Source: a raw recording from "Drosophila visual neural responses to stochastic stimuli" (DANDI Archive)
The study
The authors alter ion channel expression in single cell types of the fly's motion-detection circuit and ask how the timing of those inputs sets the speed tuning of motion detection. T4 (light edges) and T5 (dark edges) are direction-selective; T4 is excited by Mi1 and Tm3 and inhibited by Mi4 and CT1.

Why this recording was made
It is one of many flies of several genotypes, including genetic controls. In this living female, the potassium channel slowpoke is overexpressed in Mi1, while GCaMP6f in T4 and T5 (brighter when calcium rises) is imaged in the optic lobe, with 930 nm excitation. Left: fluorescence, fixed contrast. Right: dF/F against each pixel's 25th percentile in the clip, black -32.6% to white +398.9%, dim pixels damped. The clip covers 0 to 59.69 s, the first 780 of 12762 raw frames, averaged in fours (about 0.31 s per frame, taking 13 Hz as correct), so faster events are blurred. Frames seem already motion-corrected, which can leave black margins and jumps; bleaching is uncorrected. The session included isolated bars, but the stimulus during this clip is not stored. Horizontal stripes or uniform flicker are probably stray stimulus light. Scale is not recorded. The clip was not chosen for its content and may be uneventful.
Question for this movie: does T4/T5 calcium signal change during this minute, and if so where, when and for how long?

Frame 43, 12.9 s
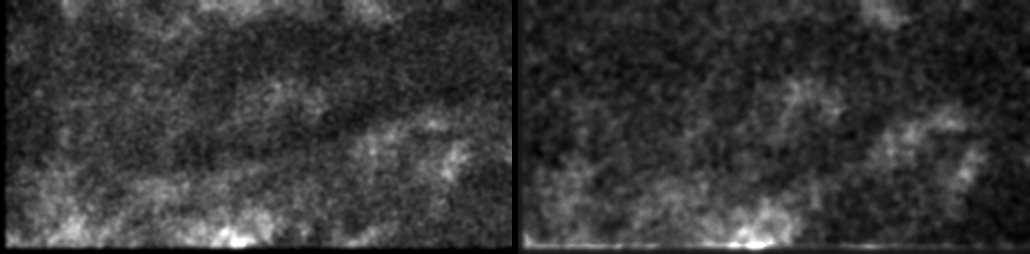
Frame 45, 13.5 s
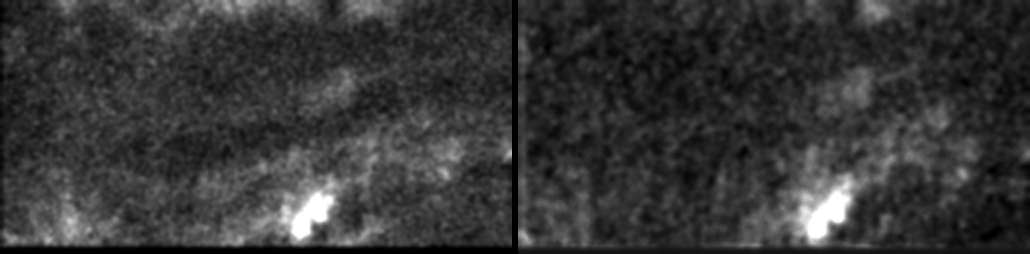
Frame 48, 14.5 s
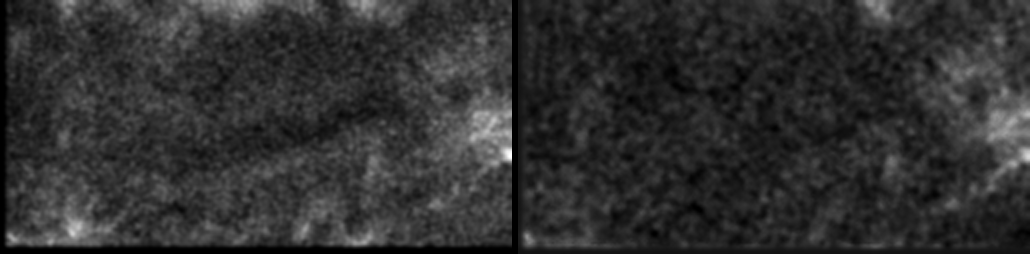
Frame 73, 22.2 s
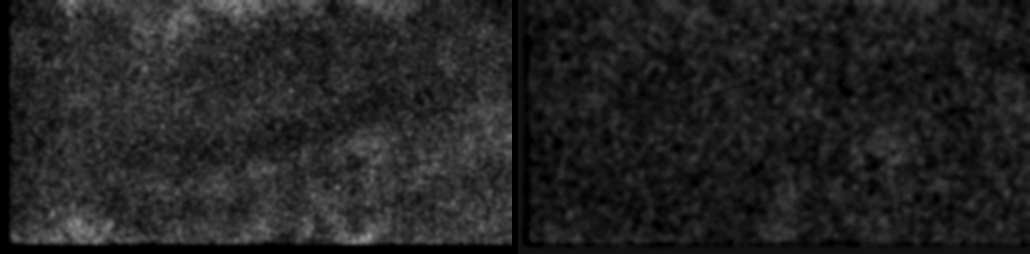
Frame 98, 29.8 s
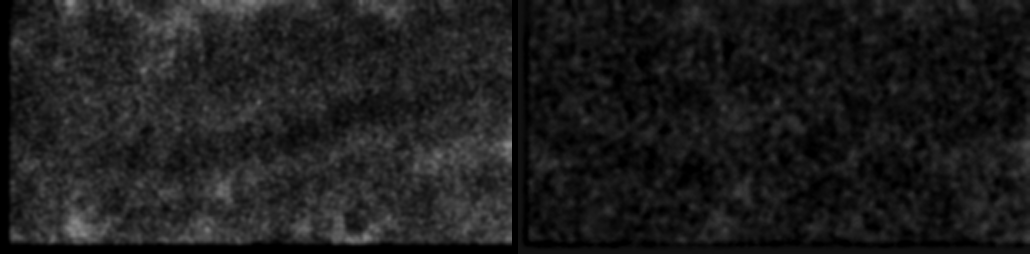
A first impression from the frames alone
Sweep direction predicts which depth of the lower band is active. Seen: the first two sweeps run along the outer part of the band (12.9-13.5 s, 25.5 s). The last two run the opposite way in a narrow row beside the dark strip (33.8-34.5 s, 45.8-46.5 s). The switch comes with the reversal and repeats within each pair. Known: adjacent lobula plate layers hold T4/T5 terminals with opposite preferred directions. Inference: the lower band holds two opponent sublayers that resting fluorescence does not separate. There are only two sweeps each way, and direction is confounded with time in the clip.

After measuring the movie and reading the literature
Opposite motions light up neighbouring fly brain layers
In four of the six flies examined, waves of activity moving one way run mainly along one thin band of the motion-detecting tissue and waves moving the opposite way run mainly along the band next to it, which fits the long-known layered map of motion direction.

T4 and T5 are the fly's first direction-selective neurons, and their terminals sort by preferred direction into lobula plate layers. Does the lower band here show that?

What cannot be tested comes first. No rightward wave follows a leftward one, the stimulus was not stored and no layer is marked, so time order, cause and layer identity remain open.

What is seen is firm. Four calcium waves cross the field: two rightward, from about 11.8 and 24 s, then two leftward, from about 33 and 45.5 s. Rightward waves peak 42-48 px from the dark strip, leftward ones 16-22 px, over x 90-150. The rule holds in 130 of 130 columns at x 60-190 but only 23 of 55 beyond. Direction preference from the first wave each way predicts that from the second, r = 0.63 against a null limit of 0.18.

The first account needs narrowing. The lower border is the image edge. Rows are biased, not exclusive: each also responds weakly to the other direction. Resting fluorescence faintly separates them.

Focus drift is a poor explanation, not an impossible one. Resting images across epochs correlate 0.80-0.90, slightly below their split-half values. But the resting humps stay put, the inner row responds at 10 s and part of the outer row at the end.

Background light rises around the first and third waves and falls around the second and fourth in four movies, though not visibly in 82909. I infer light then dark edges in each direction. Rows then differ by direction (0.62, 0.82), hardly by polarity (-0.22, 0.00), as mixed T4 and T5 terminals of one layer should.

Three of five other flies show opposed bands, two of them controls. In 82849 and 83203 the index agreement only just exceeds its null and the response maps do not favour direction over polarity, so I do not count them. All five show the same wave order, so replication does not break the time confound. The two controls show that slowpoke in Mi1 is not needed.

Averaging four frames blurs along the direction of travel, not across rows, and cannot create the split; excerpting one minute leaves direction tied to time.

The source paper could not be opened. The result is established: PMC5582866 describes layer preferences with ON and OFF edges, PMC5047565 direction-specific sublayers, PMC8769539 retinotopic layer maps. Nothing new in principle remains. The finding is real and ordinary.

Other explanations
1. Slow focus or z drift between 27 and 33 s: about 4%. For: direction and time are confounded; resting images across epochs correlate 0.80-0.90, below the split-half 0.90-0.95, so the plane is not perfectly constant. Against: best rigid shift at most 1 px against about 25 px of depth; resting humps keep their depth; inner row already bright at 9.8-10.2 s (depth 18-19) and part of the outer row active at 59-60 s (depth 36-37); three other flies show the split.
2. Light versus dark polarity, T4 against T5 at different depths: about 2%. Against: stray light and the direction-versus-polarity comparison. Polarity is itself inferred.
3. Adaptation or bleaching of the outer row: about 2%. Against: it is active again at the end, and the inner row grows in s3/s4.
4. Dendrites in lobula or medulla, or passing axons: about 4%. Against: opposed parallel rows are not expected from intermingled dendrites (inference); no neuropil marker.
5. Effect of slowpoke in Mi1: under 1% as the cause. Both controls opened show the split.
6. Processing: very unlikely. Averaging four frames smears a front by about 25-31 px along its travel, not across depth; rigid motion correction, 1 px smoothing and the percentile baseline cannot move signal between rows by direction. The excerpt is what produces the direction-time confound.

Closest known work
Nearest: PMC5582866 (opened). It states that lobula plate layers 1-4 prefer front-to-back, back-to-front, up and down (citing Maisak et al. 2013, not opened), with layer direction selectivity about 0.8, also for ON and OFF edges. Same: opposed neighbouring layers, both polarities. Different: known stimuli, no channel manipulation. Left as new: nothing in principle; only that the bands are visible in these raw clips, in two manipulated and two control flies.
PMC5047565 (opened): T4/T5 terminals imaged in the lobula plate; the four cardinal directions activate specific sublayers. Gratings rather than travelling waves.
PMC8769539 (opened): GCaMP6f in T4/T5 terminals, ON and OFF edges, opposed adjacent layers, retinotopic tuning maps; finer subtypes not testable here.
PMC13211874 (opened): direction selectivity by layer after blocking C2/C3; different manipulation.

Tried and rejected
Focus test by resting-image correlation, shift and resting depth profile: small change possible, not a 25 px switch. In the other flies resting correlation is 0.66-0.95, so focus is less secure there.
Polarity test by stray light: follows the pattern in four movies, not seen in 82909, not readable in 83432.
Wavefront restriction, lower-band null, direction-versus-polarity comparison and left-panel saturation count were added after a first draft. They support the split but show the rows are not exclusive and that it fails at x > 190.
Outer-row activity at 58-60 s is not a clear horizontal sweep, so it is no third rightward trial.
The upper area shows index agreement (r = 0.42, no separate null), but its signals are dim and patchy, so I make no layer claim.
82849 slightly exceeds its null (0.44 against 0.38); my first draft called this not significant, which was wrong, but its maps favour opposite-direction pairs, so it stays uncounted. A first registration attempt failed.

